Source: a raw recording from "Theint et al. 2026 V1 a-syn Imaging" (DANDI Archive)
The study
Lewy body dementias involve alpha-synuclein aggregates in cortical neurons and impaired visual perception. Thy1-jRGECO1a mice received alpha-synuclein pre-formed fibrils, which seed aggregates, or a control solution in primary visual cortex (V1), and were imaged awake through a cranial window over the following months. The authors ask how this pathology affects spontaneous and visually evoked activity.

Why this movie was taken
It is one of many recordings, across mice and months, made for that comparison; it was not chosen for what it shows. Mouse 13, awake and head-fixed, upper layers of V1, 2 months after injection; the file does not say which injection. jRGECO1a brightens in neurons and their processes when they fire; it does not report aggregates. Left: fluorescence, fixed contrast. Right: same field, rise above each pixel's 30th percentile, 0% (black) to +60% (white), smoothed; faint flickering grain is photon noise. By protocol, gratings in one of 8 directions were shown to the opposite eye for 1 s, with 3 s of gray between; onset times and directions are not in the file. A 59.6 s excerpt, 150 frames, each averaging 4 raw frames (10 Hz), rigidly aligned; motion in depth remains, bleaching uncorrected. Pixels 1.1 µm; orientation may be rotated or mirrored.

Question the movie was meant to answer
Which structures in this field, if any, change in fluorescence during grating presentation, when, and how strongly?

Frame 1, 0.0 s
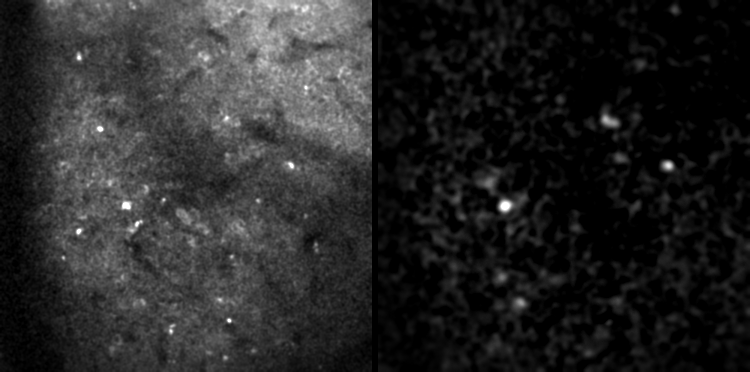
These are upper-layer neurons of primary visual cortex in an awake mouse. Thy1 drives jRGECO1a mainly in excitatory pyramidal cells, whose somata sit in a felt of dendrites and axons, the neuropil, which gives the diffuse glow here; the dark bands crossing it are probably blood vessels. When a neuron spikes, voltage-gated channels admit calcium, which binds the sensor and brightens it within tens of milliseconds, fading over several hundred. In mouse V1, many such cells prefer particular grating directions, so each grating should recruit a sparse subset. The experiment asks whether seeded alpha-synuclein alters that recruitment, though this animal's injection is unknown.

At this moment the network is mostly quiet, with calcium raised at only a few sites and no broad neuropil rise. The strongest, a compact spot reaching the top of the +60% scale, coincides with a bright punctum a few micrometres wide, smaller than a typical soma and so possibly a process cut in cross-section. Another punctum and a short, bent structure are moderately elevated. Other equally bright puncta show no rise, so brightness alone does not mean firing; they may hold accumulated sensor or autofluorescent material. Small puncta could also brighten through motion in depth, and one frame cannot link any of this to a grating.

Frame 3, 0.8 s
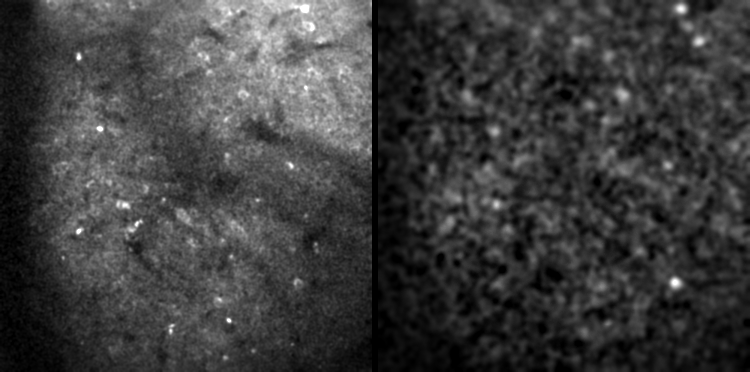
The network shifts from near quiet to a weak, widespread rise, as many dendrites and axons take up calcium together. The mean signal over the field roughly doubles, from about 5% above baseline at 0.4 s to 11% at 0.8 s. Steady compact puncta change far less than this glow, and cell and vessel outlines shift only slightly, so neuropil calcium explains the rise better than displaced tissue. A shared visual drive or an arousal or running bout could cause it, but no onset time is available to tell these apart.

A few compact sites stand out by 0.8 s, including small ring-shaped profiles that were faint or absent before. A ring is what a soma looks like when the sensor fills cytoplasm but not nucleus, so these may be neurons that fired. The body that was strongest at 0.0 s dims over the same 0.8 s, while a second body adjoining it, about 9 µm away, brightens. The first may be clearing calcium after a burst that began before the excerpt, although a small drift in depth could contribute.

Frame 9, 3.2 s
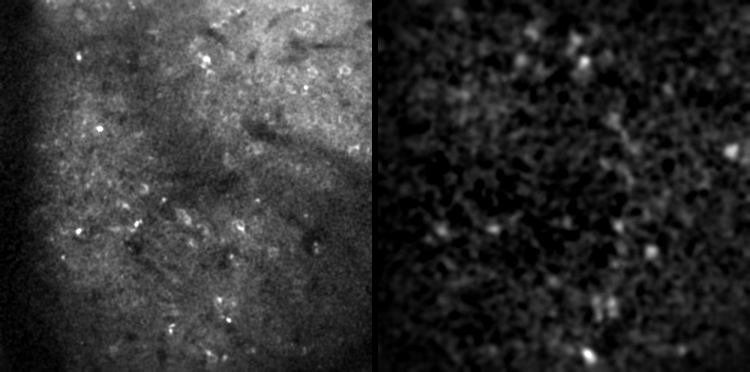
The shared neuropil signal ebbs, leaving a sparser set of compact sites. It peaks near 12% at 1.2 s, stays at about 9 to 11% until 2.8 s, then falls to 6% by 3.2 s. One burst of input would decay more smoothly than this, so several inputs in succession probably sustain the dendrites and axons before calcium clears. Cell and vessel outlines away from the active sites keep their pattern, so large movement in depth is unlikely.

The best candidate for local firing is a small structure at the lower edge of the field, which nears the top of the scale at 2.8 s and is still raised at 3.2 s. A body near the left edge reaches a similar level at 2.8 s only. The dimmer member of the bright pair loses its signal progressively after 2.0 s, as a cell or process clearing calcium would. By 3.2 s a few more soma-sized profiles have brightened in the upper and central field, as a sparse ensemble might, although small ones could still have drifted into focus. A thin, faint thread could be a dendrite filling with calcium or a displaced vessel margin. None can be assigned to a grating.

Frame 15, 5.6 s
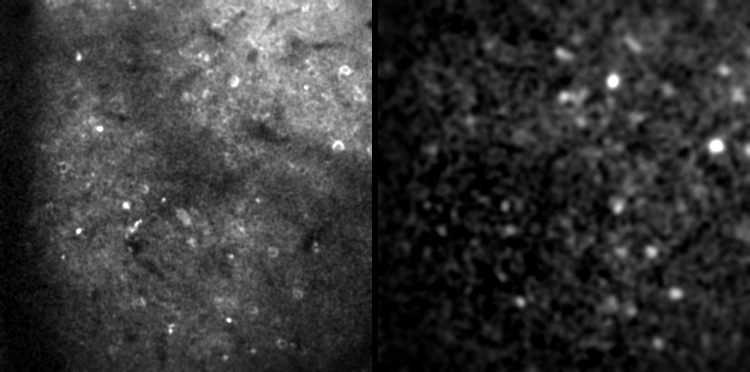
A few neurons now give the most convincing local calcium signals so far, against a neuropil that stays low. The compact sites of 3.2 s fade by 4.0 to 4.4 s, leaving weak, diffuse signal that drops again at 5.2 s. Activity then appears in sequence: the lower end of a short bent structure is raised at 4.8 and 5.2 s, with a body in the lower field joining it at 4.8 s and the compact body above it at 5.2 s. Both sites at the bent structure lose more than half of their signal by 5.6 s, as jRGECO1a does when calcium clears.

The strongest candidate for somatic firing is a ring-shaped cell near the right edge, which rises at 5.2 s and reaches the top of the scale at 5.6 s. Its cytoplasm brightens in place over two frames, as calcium accumulating during a spike burst would do. A second soma-sized body in the upper field jumps to a similar level at 5.6 s, and several fainter rings in the upper right rise with them, so this may be a loosely co-active group. Outlines across the field otherwise hold, which makes a common shift of focus less likely. A grating could recruit such a sparse set, but so could spontaneous firing.

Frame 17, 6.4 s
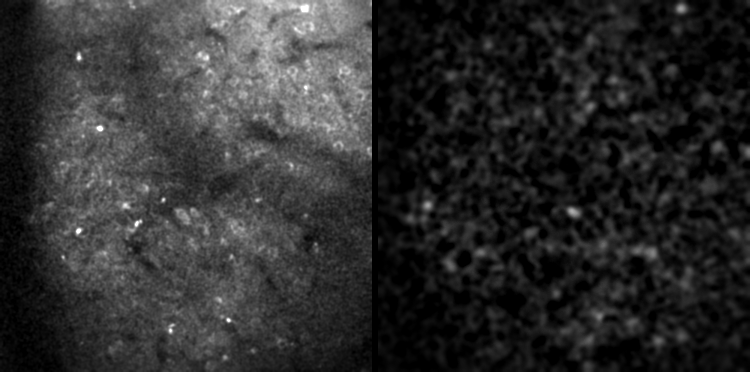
The small group of neurons active at 5.6 s falls silent, but not all at once. The upper-field body begins to fade by 6.0 s, while the ring-shaped cell near the right edge stays at the top of the scale, so it has been raised for three frames. By 6.4 s both have fallen to about a third of the scale, with the ring still faintly visible in place. That persistence supports a calcium transient in this soma, with pumps and exchangers clearing calcium once the spikes stop.

The last drop is brisk but within what the sensor allows: in mouse V1 the jRGECO1a signal halves about 0.39 s after a grating ends (PMC4846379), and saturation hides how far these cells had risen. Cell and vessel outlines hold across the step, so clearance needs no help from movement in depth. Many weaker sites fade together with the neuropil, as the end of a shared input would cause.

One of two adjoining oval bodies near the centre brightens modestly at 6.4 s, as does a compact structure at the top edge from 6.0 s. Both could be firing or entering focus.

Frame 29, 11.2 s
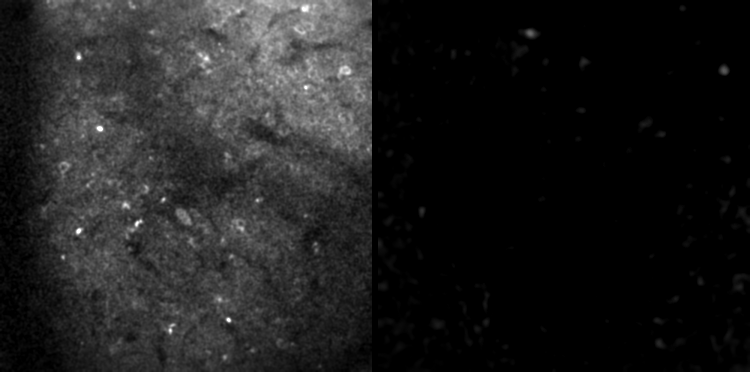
A sparse set of neurons takes up calcium together and then falls quiet, the clearest candidate ensemble so far. The field is nearly silent at 8.0 s. At 8.8 s a soma-sized body in the upper field and a ring-shaped cell near the right edge reach or approach the top of the scale, with a compact structure in the lower field and a smaller site right of centre. Outlines keep their pattern, so refocusing explains this poorly. The lower structure is not simply clearing calcium: it is raised at 7.6, 8.8 and again 9.6 s, and falls in between, which suggests separate bursts. A grating could recruit such a set, but so could spontaneous co-firing.

The neuropil then sinks from 6% at 10.0 s to 2.5% at 10.8 s, and at 11.2 s its glow lies about 14% below the surrounding seconds. Compact, steady puncta keep nearly all their contrast and the outlines do not change, so neither a loss of light nor a lasting displacement fits well. A brief lull in shared input could do this, although a quick movement within the 0.4 s average cannot be excluded. Another ring-shaped cell, higher near the right edge, brightens at 10.8 s and still shows faintly against the lull.

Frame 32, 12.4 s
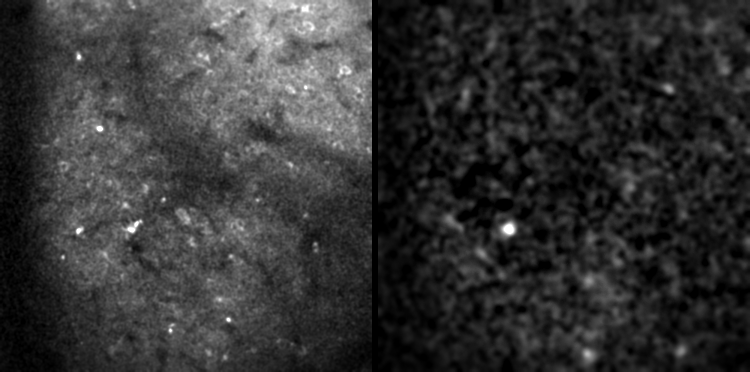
Neuropil returns to its usual level, and one small structure then becomes the strongest local signal. The glow recovers within 0.4 s and stands about 7% above baseline by 12.4 s. Outlines are the same before, during and after the lull, so resumed input to dendrites and axons fits at least as well as tissue sliding back into place.

The lower end of the short bent structure, raised earlier at 4.8 to 5.2 s, rises steeply at 12.0 s and holds at the top of the scale at 12.4 s. A process or small cell body loading with calcium during a burst would persist like this. Its bright outline broadens as the signal appears, but the tissue around it keeps its pattern and the upper part of the structure stays put, so filling with calcium explains the broadening better than an adjoining part entering focus.

A compact body in the upper right peaks at 12.0 s and is fading by 12.4 s, as a brief transient could. The ring noted at 11.2 s fades and then shows weakly again at 12.4 s, perhaps from a second small burst. None of these rises can be tied to a grating.

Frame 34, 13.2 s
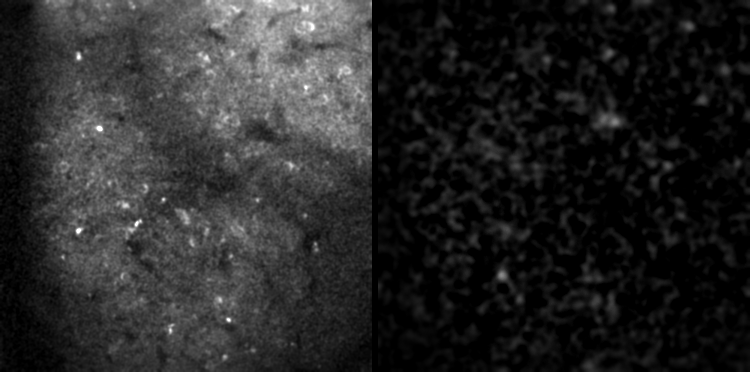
The strongest local signal ends abruptly as the neuropil also falls, and calcium clearance can account for both. The lower end of the short bent structure stays near the top of the scale at 12.8 s; by 13.2 s about a quarter of its extra brightness remains, leaving mainly the thinner upper part visible. That is quicker than a typical jRGECO1a half-decay, so a little focal drift may add to it. However, outlines around it and across the field keep their pattern through this step, and the persistence from 12.0 to 12.8 s still points to a burst. The neuropil eases from 8% to about 2% above baseline in the same step, as dendrites and axons would after a shared input ends.

Against the lowered neuropil, a group of ring-shaped somata in the upper central field and a small ring in the lower left brighten modestly at 13.2 s. They could be neurons starting to fire, or may only stand out better as the surrounding glow falls.

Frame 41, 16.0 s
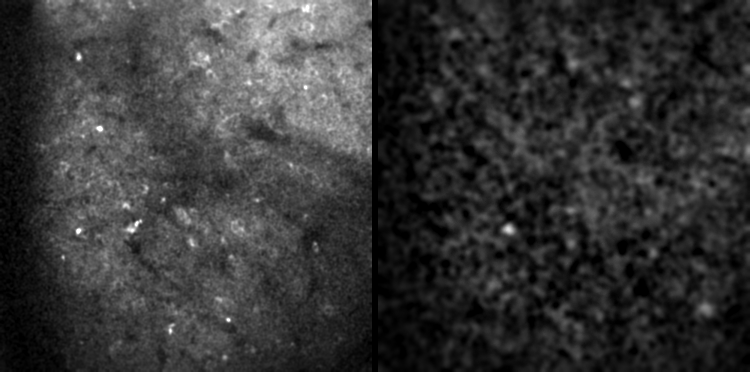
The cortex moves from brief, scattered local signals to a shared neuropil rise, starting in the upper right at 15.6 s and spreading over most of the field by 16.0 s. Dendrites and axons loading calcium together would do this, and cell and vessel outlines hold through both steps, so movement in depth is not needed to explain it.

Earlier, a small body right of centre peaks at 13.6 s, dims at 14.0 s and is near baseline by 14.4 s. It keeps its place, as a short calcium transient would. The compact body above the short bent structure is raised at 13.6 s and more weakly at 15.2 s. The two groups that brightened at 13.2 s do not develop into sustained activity.

The lower end of the short bent structure is raised at 14.8 s, reaches the top of the scale again at 15.6 s and is dimmer at 16.0 s. The surrounding tissue looks alike at high and low signal, which favours repeated firing over the tissue returning to a particular depth. The 15.6 s peak follows the rise at 12.0 s by about 3.6 s, close to the 4 s stimulus cycle, but the activity at 14.8 s breaks that interval and two events cannot establish a visual response.

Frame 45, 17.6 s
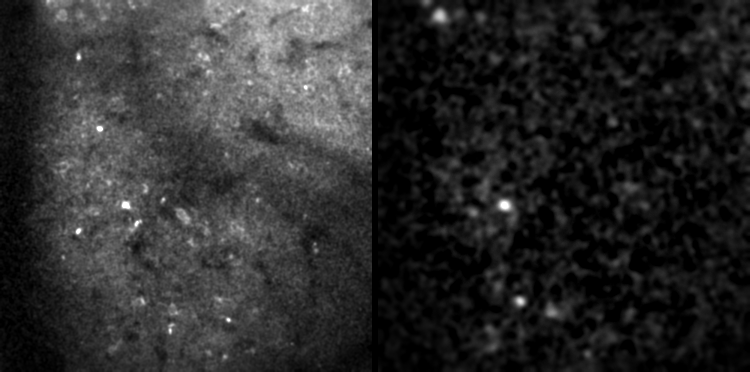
The shared neuropil rise lasts to 16.4 s and then ebbs over the next second, while brief local signals replace one another. The decline fits calcium clearing from dendrites and axons after a common input, and the outlines of cells and vessels hold as it happens.

The strongest signal is the compact body above the short bent structure. It emerges at 16.8 s, reaches the top of the scale at 17.2 s and holds there at 17.6 s, as calcium loading during a burst would do. It is dim at 16.0 and 16.4 s while the bent structure's lower end is still fading, so the two brighten at different times here. A focal plane passing between them would alter their surroundings too, and it does not; they were also bright together at 5.2 s. They are probably separate cells or processes firing independently.

A ring-shaped soma near the lower right is another firing candidate: it rises in place from 16.0 to 16.4 s and has largely faded by 16.8 s. At 17.6 s a soma at the upper left edge and a small lower body brighten, possibly by firing or entering focus. No grating can be assigned.

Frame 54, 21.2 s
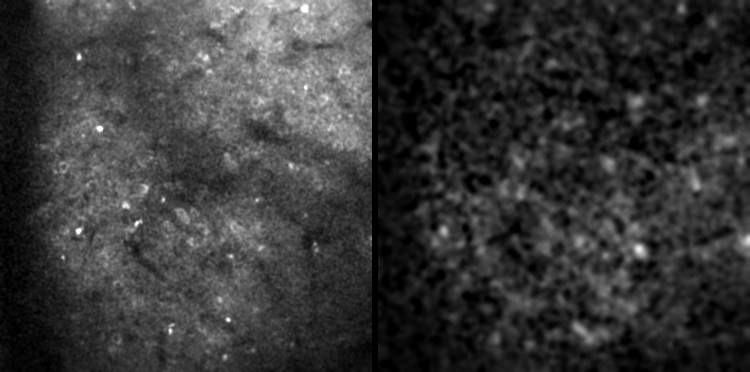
Several neurons fire in a staggered sequence, and the neuropil then brightens broadly. The clearest candidates are two soma-sized cells in the upper right. Both are at or near the top of the scale at 18.4 s and still raised at 18.8 s, and by 19.2 s the brighter has dimmed to a faint ring in place. Nearby vessel shadows barely change, so progressive calcium clearance explains this better than refocusing. A ring-shaped soma at the lower right rises with them but fades sooner. Another, near the left edge, peaks at 19.2 s and weakens by 20.0 s, so this is not one synchronous ensemble.

The lower end of the short bent structure is raised again from 18.0 to 19.2 s, less than 3 s after its 15.6 s rise, so its activity does not keep a 4 s rhythm.

Activity is sparse at 20.8 s. The neuropil rise at 21.2 s is strongest in the lower and right field, where a small body also brightens. Outlines hold and the steady puncta do not brighten with it, so shared input to this part of the tissue is the better explanation.

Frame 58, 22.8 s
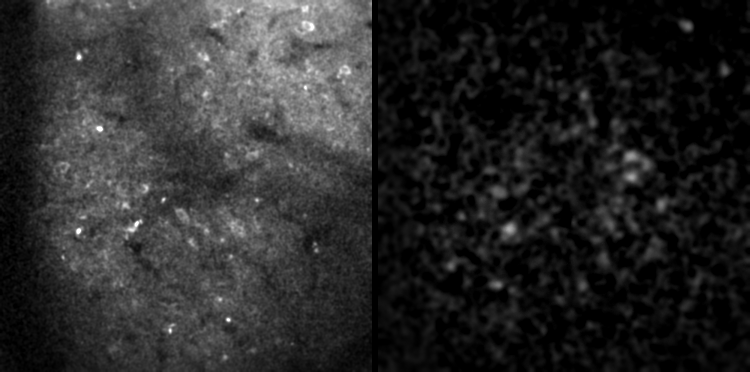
A small local group of neurons or processes takes up calcium just before the shared neuropil signal ends. The clearest candidate is an oval cell body right of centre, below the large vessel shadow. It is weakly raised at 22.0 s, saturates the scale at 22.4 s with a smaller body just beneath it, and both remain moderately raised in place at 22.8 s. That rise and partial decay fits a short spike burst followed by calcium clearance, though the two could be neighbouring cells or a soma and its process.

A compact body above them and another near the right edge are raised only at 22.4 s, so they could be brief co-firing or tissue passing through focus.

The neuropil wavers between 7 and 9% above baseline from 21.2 to 22.4 s, then drops to about 3% by 22.8 s. Cell and vessel outlines keep their pattern through the drop, so the end of a shared input is more likely than displaced tissue. The lower end of the short bent structure begins to rise again in that last step, against the falling neuropil, which favours local firing. No grating can be assigned.

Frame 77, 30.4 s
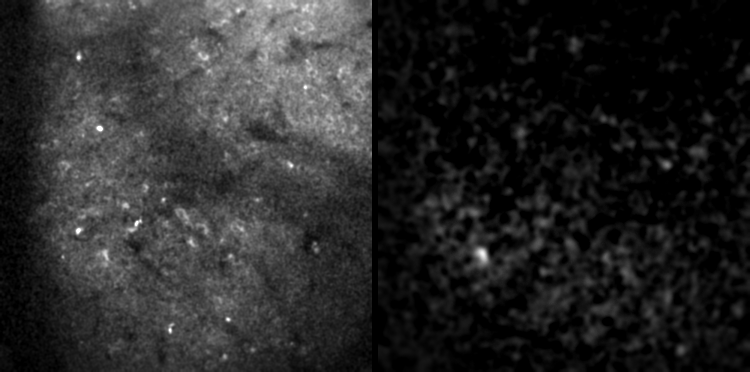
Single neurons take turns raising their calcium, with little sustained neuropil signal. A compact body in the lower field, dim but present at 22.8 s, nears the top of the scale at 24.0 s and is faint again by 25.2 s, while outlines around it do not change. Brightening in place makes a brief spike burst likely. The compact body above the short bent structure is raised at 24.4 to 24.8 s. Activity is weak at 25.2 s. At 27.6 s a ring-shaped cell near the right edge saturates while a body in the left field rises; both stay high at 28.0 s, the ring is still raised at 28.4 s, and both are down by 29.2 s. That course, over several views, is what calcium loading and clearance in two co-active cells would give.

Two further sites near that left body peak in turn, one at 29.2 s and an elongated structure at 30.4 s, possibly a soma with the base of a process. Their positions differ by a cell diameter or more, suggesting separate neurons, but a sequence alone cannot show whether activity passed between them.

By 30.4 s the neuropil signal is weaker in the upper field than in the lower, with outlines unchanged, so input may differ between the two regions. No grating can be assigned.

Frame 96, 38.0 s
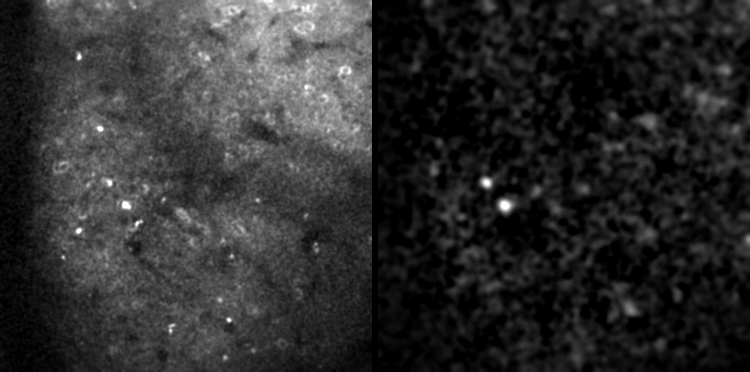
The tissue moves to another depth between about 33 and 37 s, and neurons keep firing before, during and after. Outlines change together across the field from 33.2 s, several upper central bodies come into view, and the first plane has largely returned by 37.6 s. In other head-fixed mice, motor behaviour shifts the cortex by several micrometres in depth (PMC7318612); here behaviour was not recorded. Newly visible profiles in these seconds need not be active, and the soma that saturates in the upper central field at 32.8 s could be either.

Two cells change in ways the displacement does not follow. A neuron right of centre, a ring with a short process, saturates at 33.2 s, falls, saturates again at 34.0 s and is quiet by 34.8 s. A faint ring-shaped soma at the lower right climbs from 34.0 to 34.8 s and decays by 36.0 s. Both are good firing candidates.

A small lower-left body peaks at 36.8 to 37.2 s and fades, as after a brief burst. The lower of two compact bodies above the short bent structure saturates from 37.2 s and stays near the top at 38.0 s, when the upper one joins it. It holds its signal while the plane is still shifting back, which favours firing. No grating can be assigned.

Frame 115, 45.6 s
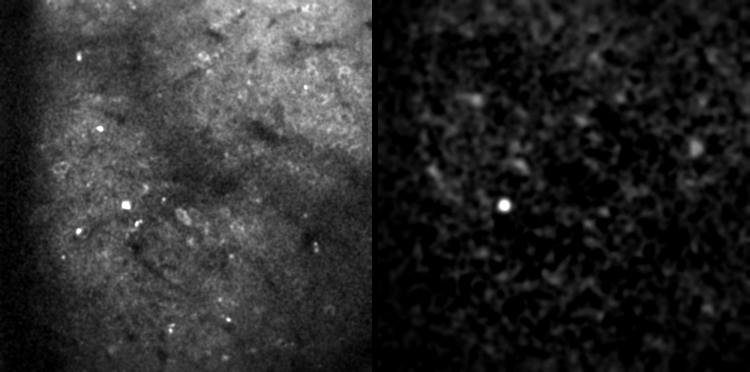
Small sets of neurons or processes continue to replace one another, now at a nearly steady depth. The pair above the short bent structure fades by 39.2 s. Three compact bodies in the upper right rise together at 38.8 s, peak at 38.8 to 39.2 s and fade over the next second, the brightest last, as a briefly co-active group would.

The neuropil rises to about 7% above baseline at 41.6 s and then ebbs step by step, to almost nothing at 43.2 s. Outlines do not change with it, so shared input followed by calcium clearance fits well. As it ebbs, the upper-right ring that fired at 18.4 s fires again: it is raised at 42.0 s, saturates at 42.4 s and is fading in place at 42.8 s.

A small body right of centre shows at 40.4 and 43.2 s while the neuropil is low. It stands out more against a dimmer surround, and the fine structure shifts slightly at 43.2 s, so a small depth change could contribute.

The lower body of the pair is moderately raised at 43.6 to 44.0 s, then rises again at 45.2 s and saturates at 45.6 s without its partner, in unchanged surroundings. Repeated firing is now the best reading of this cell or process. No grating can be assigned.

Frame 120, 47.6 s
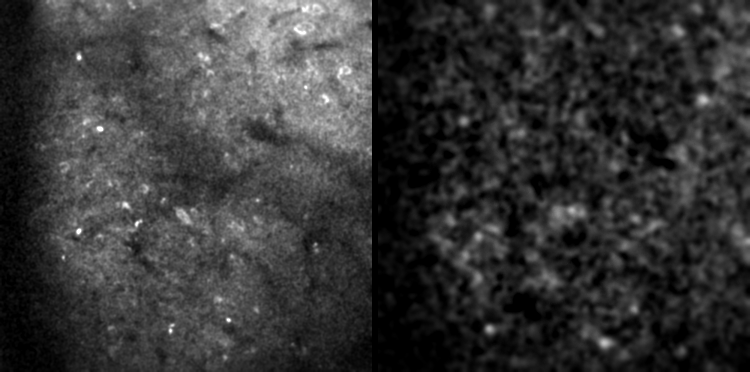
The lower body of the pair above the short bent structure loses its signal in steps, as a cell or process would while clearing calcium after a burst. It remains strongly raised at 46.0 s, is weaker at 46.4 s and is near baseline by 46.8 s. Its decline continues as the neuropil first reaches a low at 46.0 s and then recovers, and outlines around it hold, so calcium clearance is the best explanation; its bright outline shrinks simply because it is dimming.

The small body right of centre is weakly visible at 46.0 to 46.4 s with low neuropil, as at 40.4 and 43.2 s, and is lost by 47.2 s. A dimmer surround helps it to stand out, so this says little about its firing.

The neuropil then climbs steadily to about 8% above baseline at 47.6 s. Upper-right neurons take part: the ring that fired at 18.4 and 42.4 s brightens at 47.2 s, and its former partner of 18.4 s follows at 47.6 s, each in place. Vessel and cell patterns otherwise stay the same, so a shared input recruiting neuropil and somata together is more likely than movement in depth. No grating can be assigned.

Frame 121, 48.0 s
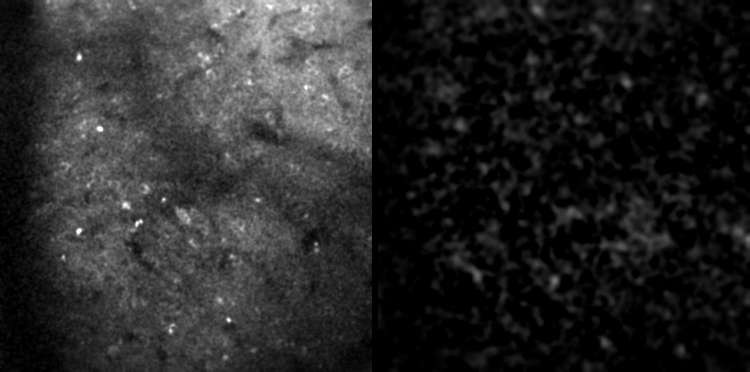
The shared neuropil signal that built up to 47.6 s falls within 0.4 s, from about 8% to 2.4% above baseline, as dendrites and axons clear calcium once a common input stops. The fall is brisk for jRGECO1a, whose signal halves in roughly 0.39 s after a grating in mouse V1 (PMC4846379). However, it brings the glow only back to its usual level, and the pattern of cells and vessels is unchanged, so displaced tissue is not the better explanation.

The ring-shaped somata in the upper right that seem to disappear are dimming with it. The compact upper-right signal of 47.6 s, in one of the cells that fired at 18.4 s, drops to a weak remnant at its site, and its earlier partner is back near its resting outline. Both had brightened during the build-up, so these look like ends of somatic transients. Vessel shadows stand out more as their surroundings dim.

A small body right of centre becomes clearer as the neuropil falls, as it did at 46.0 to 46.4 s. No new neuron stands out as active.

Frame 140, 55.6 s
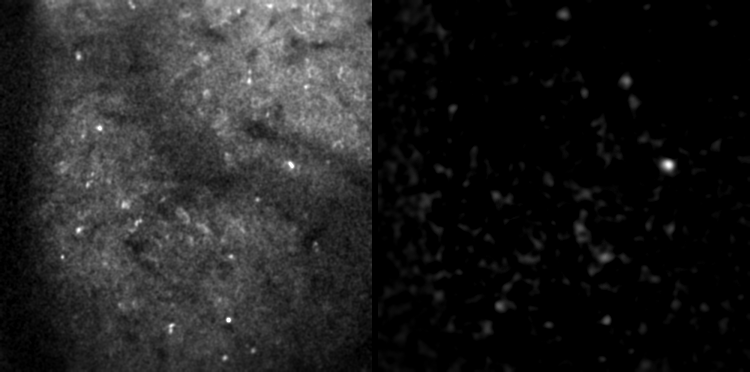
The network becomes unusually quiet, and the tissue then shifts in depth for a second time. The neuropil is almost flat at 48.4 to 48.8 s, rises weakly from 49.2 to 50.4 s, when bodies at the upper right edge also brighten, and is flat again from 50.8 s. Outlines hold until then, so this quiet precedes the displacement.

From 52.0 s outlines change together, most strongly from 54.0 s, towards the same depth as at 33 to 37 s. The upper central bodies and thin oblique process that appear at 54.4 s were visible then too and not in between, so their shared brightening marks tissue entering focus, not an ensemble. A lower soma-sized body appears with them and may do so for the same reason.

The lower body of the pair above the short bent structure is raised from 51.6 s, before the shift, and again at 52.4 s, then fades by 54.4 s, compatible with repeated bursts. A compact cell or process right of centre, below the large vessel shadow, is raised from 52.0 to 53.6 s, nearly lost at 54.4 s and the strongest signal at 55.6 s. It was often dim during the earlier displacement, so depth alone does not set its brightness; firing and focus probably both contribute. No grating can be assigned.

